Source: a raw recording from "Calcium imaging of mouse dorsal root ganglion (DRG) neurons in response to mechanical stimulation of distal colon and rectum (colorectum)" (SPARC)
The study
The authors image calcium in whole dorsal root ganglia (DRG), ex vivo and still connected to the colorectum, to map which neurons respond to mechanical stimuli (distension, mucosal shear) and chemical stimuli at the colorectum.

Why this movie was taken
It is one of many recordings across ganglia, mice and stimuli, not chosen for what it shows; it may be uneventful. L5 DRG, male mouse, 20.8 weeks, zymosan group (not explained in the record). VGLUT2 sensory neurons express GCaMP6f (brighter when calcium rises); widefield. The stimulus, read from the file name, is fluid flow along the colorectal lining (mucosal shear); onset times are not recorded. 'Lyr1' probably means a focal layer. Only a small share of a ganglion's neurons serve the colon. Top: fluorescence, reduced in size. Bottom: same field, aligned, each spot's rise over baseline relative to its surroundings (black none, white 4%), lightly smoothed; it hides field-wide changes, and focus shifts, movement or debris can light it up. Rings or crescents appearing with tissue shifts are probably dust. 175 frames, about 35 s (timing inferred from other recordings), one in 12 kept, so brief events can be missed. Scale unknown.

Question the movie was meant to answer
Do any neurons in this ganglion change calcium during mucosal shear, and if so which, where and when?

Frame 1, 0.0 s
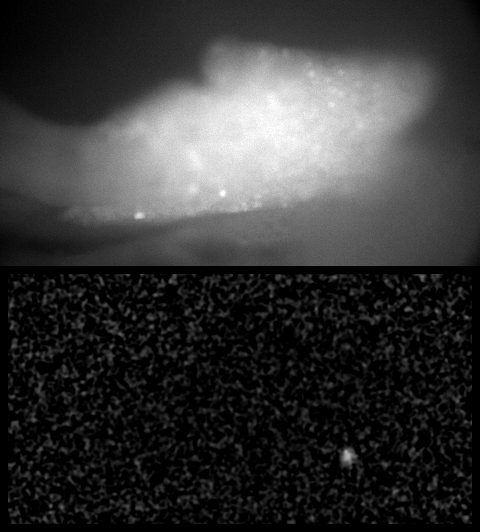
The L5 ganglion houses the cell bodies of sensory neurons, each sending one axon branch to peripheral tissue and another toward the spinal cord. Here the colorectal path is kept intact, so flow along the mucosa can deform nerve endings. In colorectal afferents generally, this opens mechanically gated channels; if spikes reach the soma, voltage-gated calcium channels open and GCaMP6f brightens within a fraction of a second, then dims within roughly a second as calcium is cleared. In a similar preparation, only 7 of 791 colorectal afferents lay in L5, and all were high-threshold distension-sensitive cells with no shear response (PMC6513768). A shear response here should therefore be rare and confined to single somata.

At this point the ganglion is mostly quiet. VGLUT2 neurons give a broad haze, because widefield light collects from many depths, with individual round somata resolved mainly near the upper edge and along the lower margin. Two somata near the lower margin are bright but show no rise over baseline, so their brightness probably reflects strong expression or steadily high resting calcium. One compact spot, by the lower margin toward the ganglion's blunt end, is already 3 to 4% above baseline. It is probably a neuron with ongoing activity lying slightly out of focus, because the raw fluorescence shows only a faint patch there. With stimulus onset unrecorded, it cannot yet be tied to shear.

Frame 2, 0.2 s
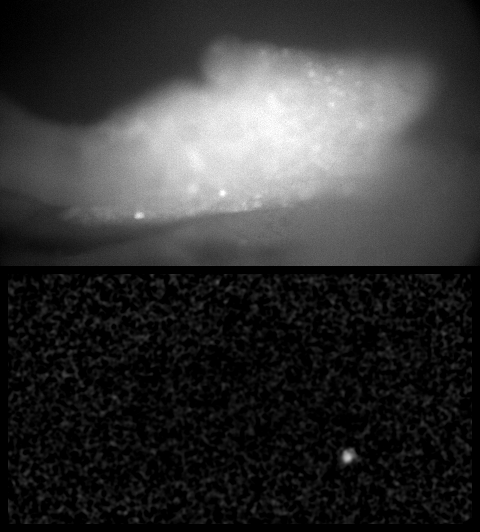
The same small site at the lower margin, toward the blunt end, stays about 4% above baseline, and no other neuron joins it. It has not moved and looks rounder and more compact, as expected if calcium is raised in a single cell body. The ganglion itself is still, so tissue movement is an unlikely cause, and a faint rounded patch at the same place in the raw fluorescence suits a soma just out of focus. The small difference between the two frames is within noise and is not evidence of further calcium entry.

If it is a neuron, it was probably active before recording began. GCaMP6f in sensory somata typically takes hundreds of milliseconds to dim after spiking, so persistence over 0.2 s cannot separate continued firing from slow clearance of an earlier calcium load. The two bright somata near the lower margin still show no rise, consistent with steady brightness rather than a new response.

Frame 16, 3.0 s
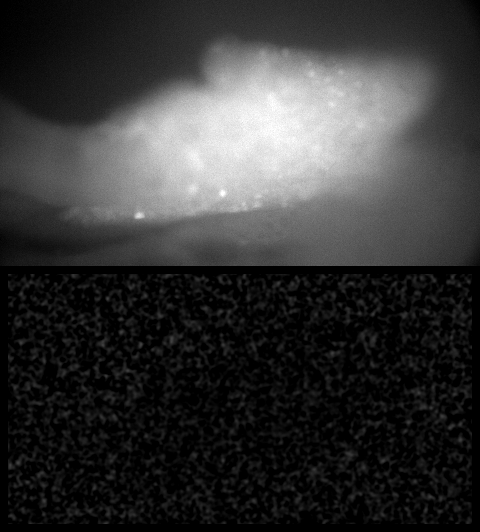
The neuron at the lower margin has probably stopped firing and cleared its calcium. Its signal held at about 4% until 1.4 s, rose to about 5% at 1.8 to 2.0 s, then fell smoothly to about 1.5% at 2.6 s and under 1% at 3.0 s. The decline follows a time constant of about 0.6 s, close to the roughly 0.7 s reported after single spikes in mouse sensory somata with a related indicator (PMC5898788). One earlier calcium load could not have sustained the two-second plateau at that rate, so repeated spiking probably kept calcium entering until it ceased, after which pumps and buffering lowered it.

The site faded in place, without neighbours changing and while the ganglion lay still, which argues against debris, movement or a broad focus shift. No other neuron responded. Without a recorded onset time, this looks most like a spontaneous burst ending, though a change in shear is not excluded.

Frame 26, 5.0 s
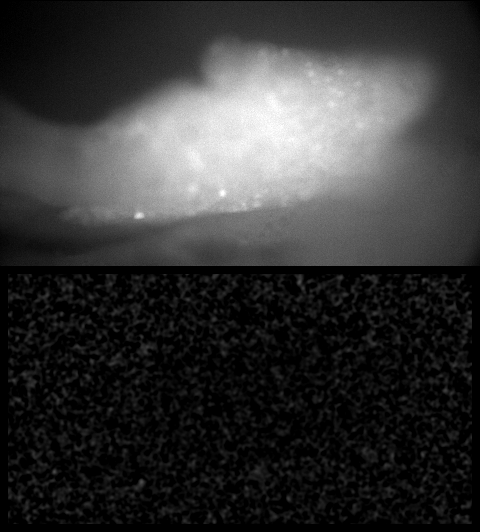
A second candidate neuron, among the somata near the upper edge toward the blunt end, probably fired a brief burst and then partly cleared its calcium. Its site was barely above background at 3.0 s, rose to about 1.5% by 3.6 s and had fallen by 4.0 s, but it lingered a little above background at 5.0 s. That fast rise and slower fade in place fits voltage-gated calcium entry during a few spikes, followed by extrusion and buffering, and the ganglion was still when it rose. The patch looks broader than the sharp somata beside it and no cell is resolved there, so the neuron may lie out of focus, and a local focus change remains possible.

The lower-margin neuron stayed quiet after its calcium cleared, so the two sites were active in succession rather than together. At about 4.6 s the whole ganglion begins a slow shift of a small fraction of a soma's width. Other shear recordings from this mouse shift at the same moment, so flow probably starts about here, pulling on the attached tissue; both signals so far would then precede it. A speck at one bright lower-margin soma at 5.0 s is best explained by this movement.

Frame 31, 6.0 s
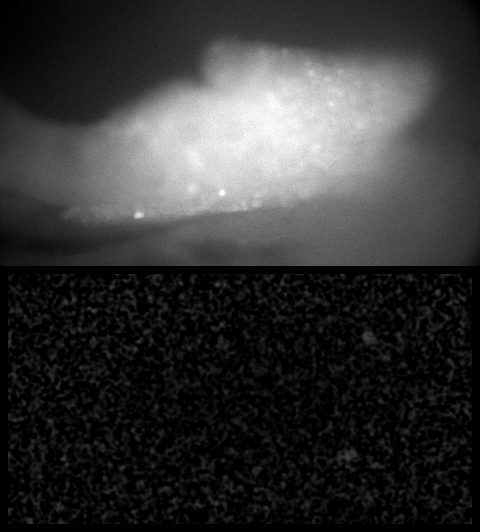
Calcium is probably rising again in two neurons toward the blunt end. Near the upper edge, at the second candidate's site, a faint patch strengthens from 5.8 to 6.0 s, before the earlier load there had fully cleared. At the lower margin, the first neuron's site jumps by about 1.5% within 0.2 s, well above its noise, as expected from one or a few spikes opening voltage-gated calcium channels. The lower rise has appeared in only a single frame, so its time course is still unknown.

The near-coincidence weakens the earlier idea that the two sites act only in succession. The ganglion is still shifting, as it has since about 4.6 s, so if that marks the start of flow, shear could be driving both. Chance could also align them, and movement could contribute to the broader upper signal.

The speck at the bright lower-margin soma lasted until 5.4 s. It appeared with the tissue shift, so imperfect alignment of that bright cell is a better explanation than a calcium change.

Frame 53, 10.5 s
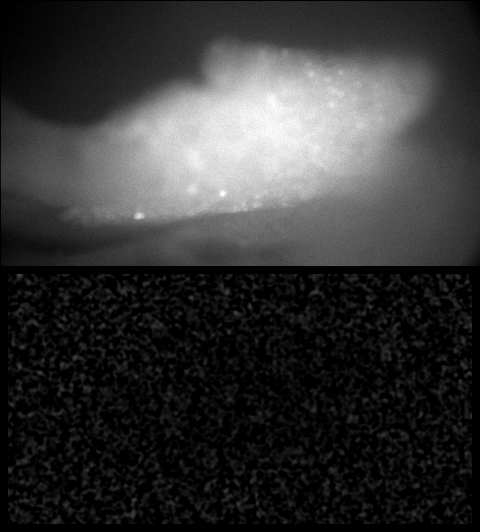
The second candidate neuron, among the somata near the upper edge toward the blunt end, probably fired a longer bout this time. Its rise of 1 to 2% persisted in place from about 5.8 s to 8.6 s and was gone by 9.1 s. If clearance takes about a second, a patch lasting nearly three seconds needs repeated calcium entry, probably spikes spread across the bout. Return at the same place makes one neuron firing in bouts more likely. The ganglion was still settling until about 8 s, however, and no distinct soma is resolved, so movement or a local depth change could contribute.

The lower-margin neuron's rise peaked at about 6.2 s and was gone by 7.0 s. It lasted several frames and faded as calcium does in a sensory soma, so a single spike or a few is likely. The two sites began together but followed very different courses, which gives only weak support for a shared drive. A faint spot about two somata from the upper site at 9.1 s is too weak to count, and a lone speck elsewhere at 9.3 to 9.7 s coincides with a brief sideways twitch of the tissue. If flow began near 4.6 s, it is evoking at most sparse firing.

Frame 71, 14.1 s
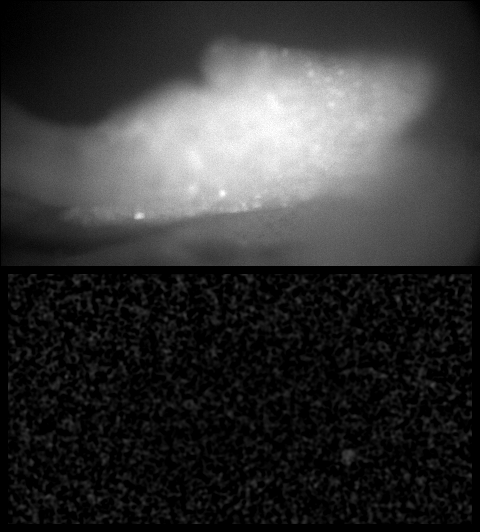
After about seven quiet seconds, the first neuron, at the lower margin toward the blunt end, has probably fired again. Its site was indistinguishable from background through 13.7 s, began to rise at 13.9 s and stood about 1.6% over baseline, as a compact, soma-like patch, at 14.1 s. An onset within 0.4 s fits one or a few spikes opening voltage-gated calcium channels faster than pumps and buffers can remove the calcium. Return at the same place, with the same shape and about the same size as the 6.0 s event, favours one cell firing intermittently.

The raw fluorescence brightens by the same small amount but shows only haze to the eye, as expected for a soma out of focus. The second candidate and the bright lower-margin somata stayed quiet, which argues against a drive shared by both sites. If flow is on, it is accompanied by a single brief event in about seven seconds, and spontaneous firing would look the same.

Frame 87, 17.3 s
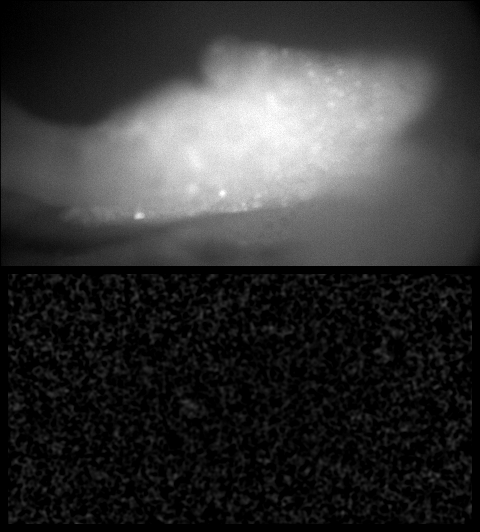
The first neuron, at the lower margin, probably fired only one or a few spikes. Its rise held at above 1% from 14.1 to 14.5 s, was fading at 14.7 s and had gone by 14.9 s, and it did not return. A sharp rise followed by loss over about 0.6 to 0.8 s is the expected shape of a single GCaMP6f transient in a sensory soma, and it resembles the 6.0 s event in size and duration. Transients of this kind track individual action potentials in the same type of preparation (PMC6513768).

The ganglion then stayed essentially quiet. A barely detectable patch near the upper edge at 16.7 and 17.3 s lies about two somata from the second candidate's site, which remains at background, so it is not a new bout in that cell. At 17.3 s, a faint, irregular patch also appears in the mid-ganglion haze toward the tapered end, where no soma is resolved. It could be a deeper neuron blurred by scatter, but both signals are near noise and must persist or strengthen to count. Nothing here shows a coordinated shear response.

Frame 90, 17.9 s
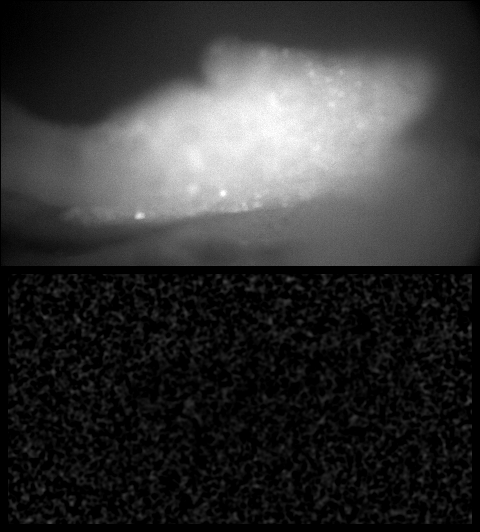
A third candidate neuron, deep in the mid-ganglion toward the tapered end, may have fired briefly and be clearing its calcium. Its patch stayed in place after 17.3 s, looked more compact at 17.5 s, then weakened through 17.7 s to a remnant barely above background at 17.9 s. Four successive frames at one site make random noise less likely, and the fade over roughly half a second resembles the earlier ones. The rise is under 1%, but haze from cells above and below would dilute a buried neuron's signal, so its true calcium change could be larger. Faint crescents lie beside the site and the field is still jittering slightly sideways, so dust or movement remains a serious alternative.

The faint patch near the upper edge still lies beside the second candidate's site rather than on it, and that cell shows no new bout. The lower-margin neuron stayed quiet. No shear response beyond such weak, single-site signals is evident.

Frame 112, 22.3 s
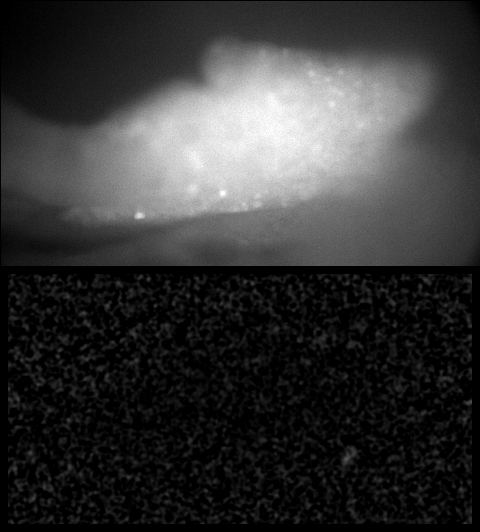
The first neuron, at the lower margin toward the blunt end, has probably fired twice in this interval. A patch of about 2% appeared there abruptly at 19.5 s, was still strong at 19.7 s and was gone by 20.3 s. After two quiet seconds, a second rise of about 1.6% is present at 22.3 s. Both fit one or a few spikes letting calcium in faster than pumps can remove it.

Repeated returns to the same place, with nearly the same size and duration, favour one intermittently active cell giving discrete, perhaps single-spike, transients. The patch at 22.3 s is bent and elongated because a weaker lobe on its blunt-end side lights with the core; the lobe is dim enough for noise to change the outline. The gaps since 6.0 s of about eight, five and three seconds are irregular, so no rhythm is apparent.

The mid-ganglion candidate had faded by 18.7 s, and the second stayed near background. Activity remains confined largely to one cell, with no coordinated shear response.

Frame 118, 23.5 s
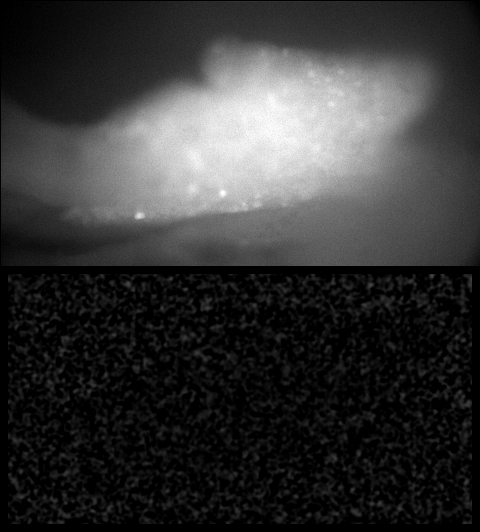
The first neuron, at the lower margin toward the blunt end, has probably stopped firing and cleared its calcium again. Its patch was at least as strong and more compact at 22.5 s, weak at 22.7 s and lost in the background by 22.9 to 23.1 s. A detectable signal lasting about 0.6 s fits one or a few spikes followed by pumping and buffering. Loss at this pace is normal for GCaMP6f in sensory somata, where individual spikes are resolved at up to four per second (PMC6513768), so it needs no movement to explain it.

From 22.3 to 22.7 s a very faint patch also lingered near the upper edge. It lies several somata from the second candidate's site, where ring-shaped marks appear when the tissue shifts, so it is probably dust rather than a second neuron. By 23.5 s no neuron stands out, so no sustained shear response is evident.

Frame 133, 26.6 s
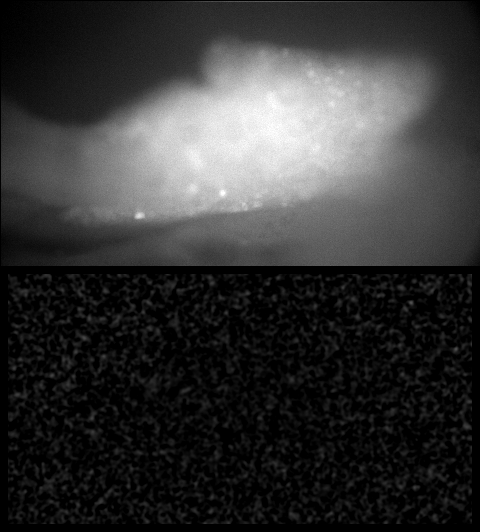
The ganglion is quiet over these three seconds: no neuron shows a calcium rise that stands out from the background, and the flicker that remains shifts from frame to frame instead of holding at a soma. All three candidate sites, at the lower margin, near the upper edge and in the mid-ganglion haze, stay at baseline. The two bright lower-margin somata keep their steady fluorescence, which again fits strong expression or high resting calcium better than a response.

If the tissue shift at about 4.6 s marked the start of flow, and flow has continued since, it is not driving detectable sustained firing in the neurons seen at this depth. Colonic afferents could be silent because flow is below their threshold, because they have adapted, or because few of them lie in this ganglion, which in a similar preparation held under 1% of colorectal afferents (PMC6513768). A few spikes in a deep, blurred soma would probably also be lost in the haze. Flow was not recorded, so the quiet could still be unstimulated rest.

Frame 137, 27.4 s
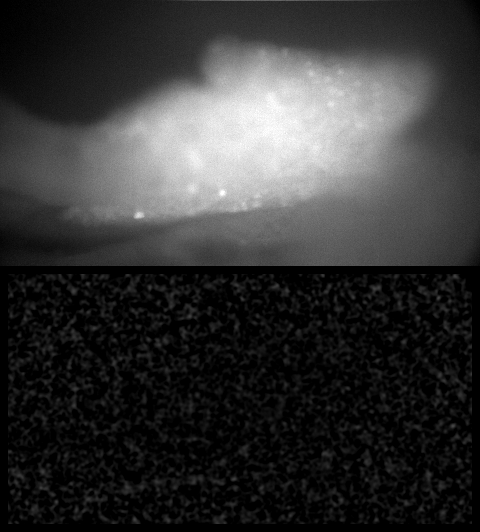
The ganglion makes a small, abrupt shift between 26.4 and 26.8 s and then begins to drift slowly. Other shear recordings from this mouse shift back at almost the same moment, after a displacement that began near 5 s, so flow along the colon probably stops here and releases its pull on the tissue. No neuron shows a clear calcium rise at this change. The very faint, broken band along the lower margin at 27.4 s, near the bright somata, follows the tissue edge across many cell widths instead of filling one cell body, as expected from this movement rather than from several neurons firing together.

The first neuron has now shown no detectable rise for more than four seconds, similar to some of its earlier gaps, so this does not show that its intermittent activity has ended. It was visibly quiet both before and just after the shift, so any shear ending here evokes no immediate somatic response at this depth.

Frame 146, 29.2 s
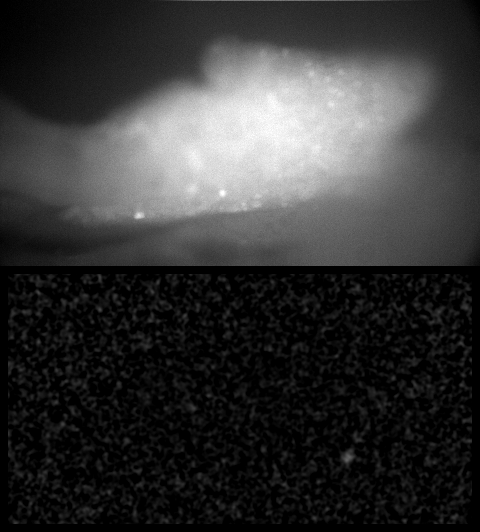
The first neuron, at the lower margin toward the blunt end, has probably fired again, in two brief transients. Its site rises to about 2% at 28.4 s, fades almost to baseline at 28.8 s and jumps to nearly 3% at 29.2 s, as if calcium were mostly cleared before more entered. It returns about six seconds after its last event and nearly two seconds after the tissue shift at 26.6 s. The tissue is now only drifting smoothly, so movement does not explain these abrupt rises. If the shift marked the end of flow, the cell is firing after shear rather than during it.

A faint patch at the third candidate's site, in the mid-ganglion haze, emerges at about 27.4 s and fades slowly through 29.2 s. It could be renewed activity in a deep neuron. However, it starts less than a second after the shift and lasts as the tissue drifts back, with no soma resolved, so movement or dust is at least as likely. The two sites start about a second apart, which does not suggest a common drive.

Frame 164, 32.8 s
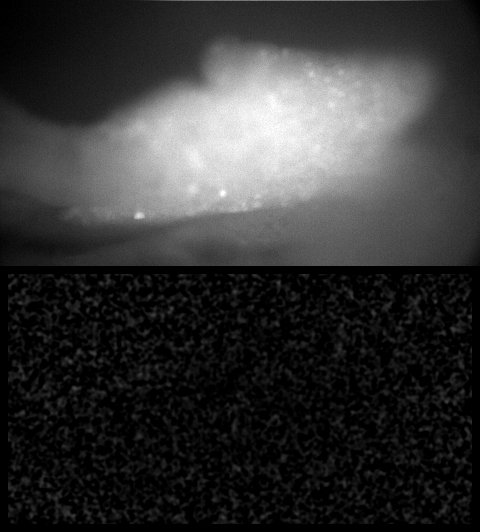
The first neuron, at the lower margin toward the blunt end, is probably firing brief events at shorter intervals than before. Its site is near baseline at 29.8 s, rises to about 2% at 30.4 to 30.6 s and is lost by about 31.4 s. It jumps again to about 3% at 32.0 s and is gone by 32.8 s. With the events at 28.4 and 29.2 s, it has fired four times within about four seconds, after gaps of roughly three to eight seconds.

Each event rises within 0.2 to 0.4 s and fades over about 0.8 s, the sharp-rise, slower-fall shape of a GCaMP6f transient in a sensory soma. The tissue is drifting smoothly without jumps, so repeated movement is an unlikely cause. The quickening reflects either a change in spontaneous firing or a stronger drive. If the shift at 26.6 s marked the end of flow, direct shear is not that drive, although a delayed after-effect is possible.

The third candidate's faint signal has faded. A weak mid-ganglion patch at 32.2 s lasts one frame, so no second neuron is convincingly recruited.

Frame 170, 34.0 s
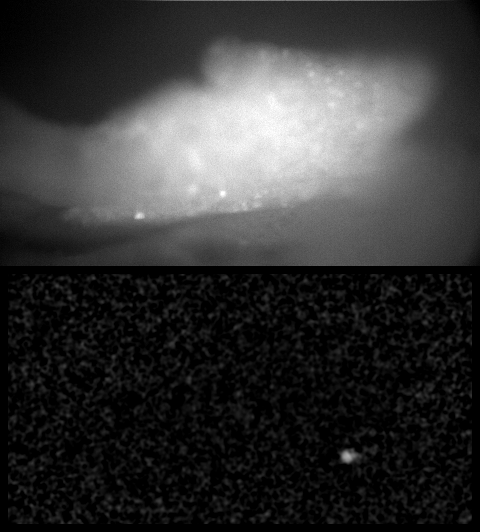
The first neuron, at the lower margin toward the blunt end, is probably beginning its strongest burst since the start of the recording. Its site is at baseline through 33.2 s, barely rises at 33.4 s, stands at about 2% at 33.6 to 33.8 s and reaches about 3.5% by 34.0 s, above the 1.5 to 3% of its isolated events. Rather than fading over 0.8 s as those events did, the signal keeps growing. That fits a spike train in which each calcium entry adds to the last faster than pumps and buffers clear it.

This growth in one compact place, with the neighbouring margin unchanged and the tissue nearly still, makes random noise very unlikely and movement improbable. A weaker extension toward the blunt end accompanies it, as in some earlier events at this site, and could be blur or another part of the same cell.

The second and third candidates stay quiet. The burst starts about seven seconds after the tissue shift that probably marks the end of flow, so spontaneous bursting or a slow after-effect fits better than shear itself.

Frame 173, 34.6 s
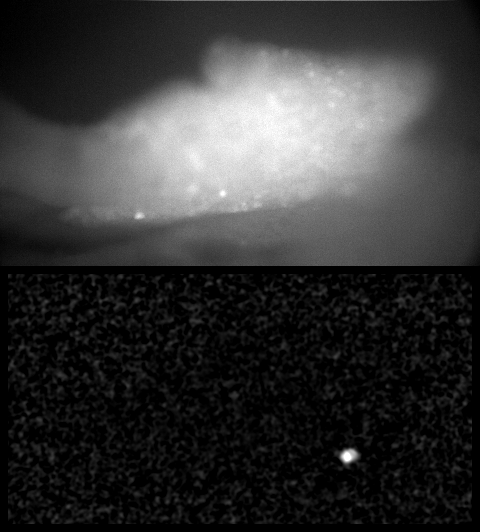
The first neuron, at the lower margin toward the blunt end, is probably still firing, with calcium entering faster than it is removed. Its signal climbs from about 3.5% at 34.0 s to between 6 and 7% by 34.4 to 34.6 s, most steeply up to 34.2 s, and now exceeds the roughly 4 to 5% plateau at the start of the recording. If an isolated event of about 2% with a 0.6 s decay is one spike, this level would need roughly five spikes per second. A smooth climb over about a second, fixed in place while the tissue is still, makes this the recording's strongest neuronal event.

The dimmer lobe on the blunt-end side has strengthened as well, but it stays at a little under half the core's rise, the same proportion as in the opening seconds. That fixed ratio fits uneven light from one soma or its blur better than a second neuron being recruited.

No other candidate joins in. The burst comes well after the tissue shift that probably marks the end of flow, so spontaneous firing is the likelier source.

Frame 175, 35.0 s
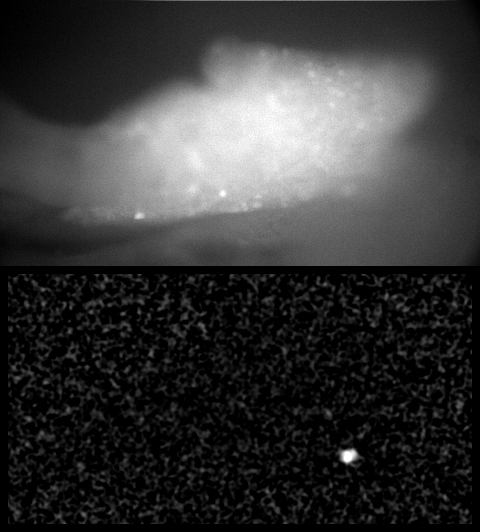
The first neuron, at the lower margin toward the blunt end, still holds a high and slowly rising calcium load as the recording reaches its end. Its signal is about 7% over baseline at 34.8 and 35.0 s, with no fade. The isolated events were lost within about 0.8 s, so this persistence suggests that spikes are still admitting calcium, although a larger load saturating buffers and pumps would also clear more slowly. The adjoining lobe keeps pace with the core, so further recruitment is not shown. A faint rounded patch now marks the site in the raw fluorescence, which suits an out-of-focus soma.

No other neuron joins in. Over the movie, then, one marginal neuron shows convincing activity, as an opening burst, scattered brief transients and a late sustained rise, while the two other candidates remain doubtful. Its opening burst came before, and its late rise after, the two tissue shifts that probably bracket the flow, so nothing points to shear as the cause. How it recovers cannot be seen.

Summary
The L5 ganglion holds sensory somata whose axons reach peripheral tissue, in a few cases the colorectum. When spikes reach a soma, voltage-gated calcium channels open and GCaMP6f brightens; pumps and buffers then lower calcium. Most VGLUT2 neurons showed no detectable change. One site at the lower margin, toward the blunt end, very probably a single slightly out-of-focus neuron, was already about 4% above baseline at 0.0 s, reached 5% by 2.0 s and then cleared with a time constant of about 0.6 s. Brief transients of about 1.5 to 3%, each lasting under a second, followed at 6.0, 14.1, 19.5 and 22.3 s, then at 28.4, 29.2, 30.6 and 32.0 s. From about 33.4 s calcium climbed to about 7% and was still high at 35.0 s. Two doubtful candidates gave weak signals: one near the upper edge (3.2 to 5 s and 5.8 to 8.6 s), one in the mid-ganglion haze (17.3 to 17.9 s and 27.4 to 29.2 s). The whole ganglion shifted slightly from about 4.6 s and again at 26.6 s.

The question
Partly answered. One neuron, at the lower margin toward the blunt end, very probably changed calcium: it was high from 0.0 to 2.0 s, gave eight brief transients, then rose strongly from 33.4 to 35.0 s. The frames at 0.0 and 35.0 s show this best; those at 22.3 and 29.2 s show brief events at the same place. The upper-edge candidate is a possible second neuron, since a patch also lights at that place in the distension recording at the same focus, but no soma is resolved. The mid-ganglion candidate is too weak, and too close to a tissue shift, to count.

Shear is probably not the cause. Flow times are not recorded, but two other shear recordings from this mouse show tissue displacement starting near 5 s and released near 27 s, so flow probably ran over that period. The neuron was most active before and after it and gave only four brief events within it. It also fires before any tissue movement in the distension recording of the same field, so it is spontaneously active. This agrees with earlier work in which L5 held 7 of 791 colorectal afferents and none responded to shear (PMC6513768).

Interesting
1. The marginal neuron's brief events look like single action potentials: similar in size, rising within 0.4 s and fading within about 0.8 s, as GCaMP6f transients tied to individual spikes do in this type of preparation (PMC6513768). On that assumption the late rise would need roughly five spikes per second. Confidence is moderate, because one frame in 12 was kept. Full-rate traces with an intracellular recording would test it.

2. Firing quickened after the probable end of flow: four events in 22 s, then four in about four seconds, then a sustained rise. This could be chance in a bursting cell, release from an inhibitory effect of flow, or a delayed after-effect. Intracolonic zymosan is used elsewhere to induce colorectal hypersensitivity (PMC3477568), so raised excitability is one guess. Confidence is low with one trial. Repeated trials with logged flow, no-flow recordings and saline-treated mice would separate these.

3. In the distension recording of the same field, this neuron's largest rises come about 1 to 2 s after tissue shifts that probably mark pressure steps. It may be a distension-sensitive afferent with ongoing firing, the type expected in L5. Confidence is low, because it also fires without distension. Pressure-logged repeats would test this.

4. Two somata near the lower margin stayed bright without a convincing response. Strong expression or high resting calcium could explain this; I am confident of the steadiness, not the cause. Calcium-free solution, a ratiometric indicator and a depolarising potassium test could distinguish healthy from calcium-loaded cells.

